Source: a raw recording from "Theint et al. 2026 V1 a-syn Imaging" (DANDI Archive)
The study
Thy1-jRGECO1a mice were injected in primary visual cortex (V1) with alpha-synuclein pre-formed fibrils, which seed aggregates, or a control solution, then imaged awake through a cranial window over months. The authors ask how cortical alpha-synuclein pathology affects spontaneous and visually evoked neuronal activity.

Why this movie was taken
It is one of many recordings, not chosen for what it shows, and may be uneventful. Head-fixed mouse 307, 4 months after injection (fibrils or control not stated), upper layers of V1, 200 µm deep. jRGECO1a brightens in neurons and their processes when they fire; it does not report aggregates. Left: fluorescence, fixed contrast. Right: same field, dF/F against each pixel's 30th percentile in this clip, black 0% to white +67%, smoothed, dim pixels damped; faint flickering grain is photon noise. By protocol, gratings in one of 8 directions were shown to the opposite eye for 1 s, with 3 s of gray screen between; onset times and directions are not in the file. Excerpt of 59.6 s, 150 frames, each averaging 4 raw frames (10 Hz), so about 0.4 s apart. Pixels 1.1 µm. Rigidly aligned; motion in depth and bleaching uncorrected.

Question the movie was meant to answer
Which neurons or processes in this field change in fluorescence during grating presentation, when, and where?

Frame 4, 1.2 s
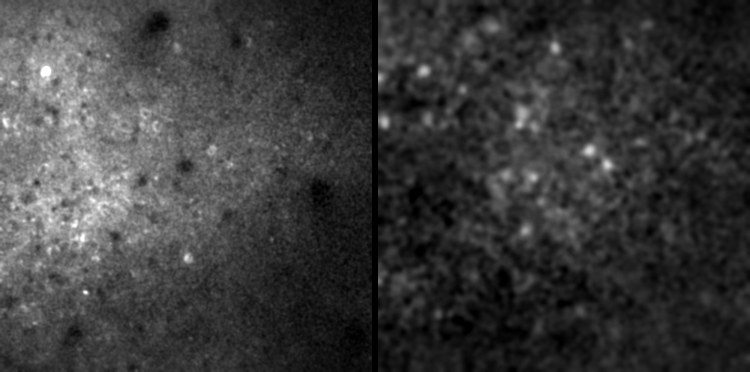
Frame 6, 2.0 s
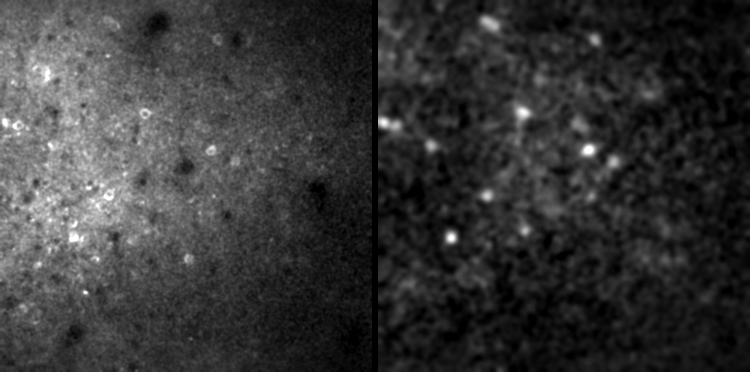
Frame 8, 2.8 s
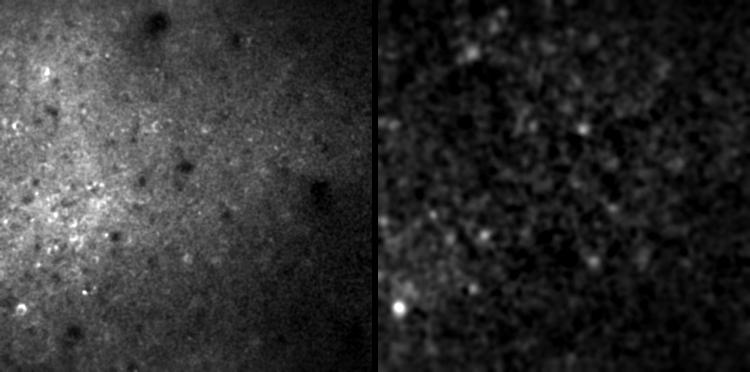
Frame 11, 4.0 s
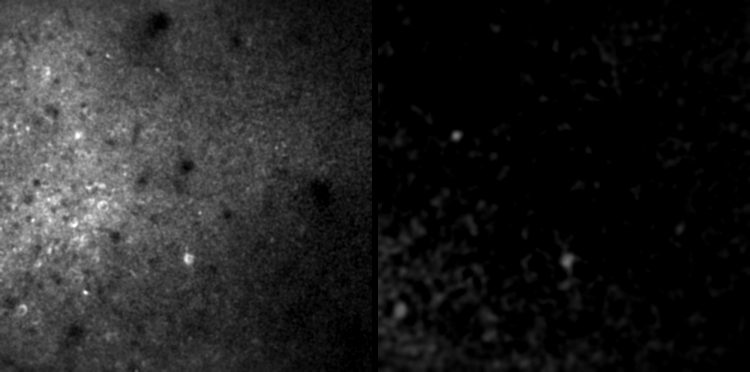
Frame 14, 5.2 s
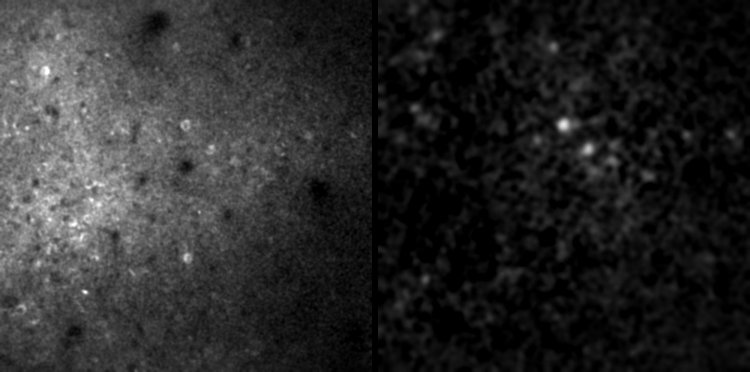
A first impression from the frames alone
Active-cell pattern seems to repeat every 32 s (8 trials), as a fixed order of 8 directions would predict. The notes treat recruitment as changing from cycle to cycle, but responses eight cycles apart look alike. The 1.2-2.0 s response has an outer-edge soma, a cluster with a downward tail, a mid-field neuropil patch, and the central cell. The 34.0-35.6 s response shows these elements again, with the central cell about 1-2 s later. The kymograph neuron is strong near 10 and again at 41-42 s, strong at 13.2-13.6 and clear at 45.6 s, absent at both 17.6 and 49.6 s, and weak at both 25.6 and 57.6 s. The neuron below the bright neuropil is active at 20-22 s and again at 52 and 54 s. Background: 8 directions on a 4 s cycle give a 32 s sequence if the order is fixed. Inference: single-cell variability may largely be direction tuning with a repeating order, so tuning might be partly recoverable without the log. Counter-evidence: the kymograph neuron is silent at 1.2 s but strong at 33.6 s, the lower neuron's 27.2 s bout has no evident partner at 59.2-59.6 s, and pairs were chosen post hoc from at most seven.

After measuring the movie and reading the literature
Neuron firing pattern recurs eight visual trials later
In one recording from a mouse's visual cortex, the set of neurons lighting up in a 4-second trial resembled the set eight trials (32 s) later in all 7 pairs that could be compared, as expected if eight grating directions were shown twice in the same order, although the order itself could not be checked.

The deciding test, the stimulus log, could not be run, and the pattern is clear in only one of three grating movies. Within that movie it is strong.

V1 neurons prefer particular directions or orientations of a moving grating. If eight directions are shown in an order that repeats, the set of active neurons should recur every eight trials. The first reader saw this by eye and warned that the pairs were picked afterwards. Activity peaks every 4 s, giving 15 trials. I extracted background-subtracted traces from 174 active spots, removed the average trial pattern, and compared all trial pairs. Similarity was 0.17 at eight trials and no higher than 0.01 at any other separation from 1 to 13 (z 5.4, p 0.00005). Seven of seven pairs were positive, the best one-to-one matching was exactly the eight-trial shift, and nearest-neighbour matching was right in 13 of 14 cases, against at most 9 in shuffles. The similarity rises and falls with the response.

Several results count against a clean reading. Whole-frame changes partly recur at 32 s (correlation 0.50), as does resemblance to the mean image (0.27). Regressing these and image shift from every trace lowers similarity only to 0.134 (z 4.5), but one pair falls to zero. Some places without detected cells show a faint repeat (up to 0.02), from tuned neuropil or residual motion in depth. The effect is carried by a minority of cells: dropping the strongest 40 of 174 leaves 0.009, and 47 of 229 repeat individually. Of the reader's examples, the central and edge cells repeat well (0.78, 0.82), the kymograph and lower cells weakly (0.38, 0.17). Mouse 432 is suggestive only and mouse 969 shows nothing. None of three spontaneous movies shows it.

Could processing have produced it? Averaging four raw frames and smoothing cannot create a 32 s repeat; the display baseline is constant over time, and I measured the fluorescence panel. Pixel noise does not repeat, so the clip is not looped. The 59.6 s excerpt is a real limit: it holds just under two passes, so 'every 32 s' rests on one repetition.

What is seen is a recurrence; that direction causes it, and that the order was fixed rather than shuffled once and reused, are inferences. Tuning cannot be separated from effects of the preceding grating. The claim that single-cell variability is largely tuning is not supported. Direction decoding from V1 population patterns is established (PMC4040453), and the period would come from the stimulus program. The source paper could not be opened. What remains is practical: stimulus classes, without labels, may be recoverable in recordings with strong responses.

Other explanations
1) Chance or post hoc pairing: p 0.00005 and 13 of 14 matches; about 1%.
2) Order shuffled afresh in each block: seven positions would match by luck 1 time in 40,320; under 1%. One random order per recording, then reused, is NOT excluded and cannot be told from a study-wide order.
3) Brightness or motion in depth recurring at 32 s: my first pass wrongly said the sharp whole-frame changes have no 32 s spacing. Some do (17.6 and 49.6 s; 26.4 and 58.4 s); frame-change correlation at 32 s is 0.50, although it is 0.57 at 12 s, and resemblance to the mean image is highest at 32 s (0.27). In-plane shift does not recur (-0.02, 0.04) and is at most 0.4 px. These steps are roughly proportional in dark and bright regions, about 13%, so not an additive screen-light leak. Regression leaves z 4.5. A minor contribution is likely; as the whole cause about 6%.
4) Slow 32 s state rhythm: global amplitude correlates at lag 8 (r 0.54 over 7 pairs), but lags 7 and 9 are not raised; about 3%.
5) A few strong cells: partly true, as similarity is 0.009 after dropping the top 40 of 174.
6) Neuropil: coarse tiles show lag 8 weakly (0.08, p 0.025, 4 of 7 pairs positive), and lags 1 and 3 are as high (0.07, 0.08).
7) Adaptation to, or learned prediction from, the preceding grating: a repeated order makes this inseparable from tuning; a contribution is possible.

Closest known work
Nearest, PMC4040453 (passages opened): 8 grating directions, 10 repeats, mouse V1, direction decoded from single-trial population patterns by template matching. Same principle; it used known labels, light anaesthesia and a dye. What is left as new is only a property of this recording: the repeat can be found without a log.
PMC6181368 (passages opened): Thy1-jRGECO1a V1 neurons tuned to 8 directions, single trials and 5-trial averages plotted. No recovery of order.
PMC9981605 (passages opened): random against rotating, predictable gratings in mouse V1, with decoding; predictability alters responses. 4 Hz without gaps, known labels.
PMC11015011 (abstract only): model-free ensembles in mouse V1 under visual stimulation.
PMC8643497 (one passage opened): cortical activity in an alpha-synuclein model; no grating passage found.

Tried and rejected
Quadratic detrending gave positive lag 8 in a spontaneous movie too (z about 2), so it was rejected as biased. Aligning stimulus phase across mice: peak phases were 5, 21 and 37 of 40 raw frames, and the peaks in the other two are broad, so a shared order could not be tested. Per-cell repeatability elsewhere: 23 of 294 (mouse 432), 8 of 146 (mouse 969), and 17 of 226 in a spontaneous movie, so per-cell counts do not separate gratings from spontaneous activity there. Subsampling the main movie to 30, 60 and 95 ROIs keeps mean z at 3.2, 4.0 and 5.0, so ROI number alone does not explain the absence in mouse 969. ROIs guessed for the tailed cluster gave r -0.28 and 0.78 driven by two late trials at a different place; neither is used. The first motion script failed at one function and was rerun.

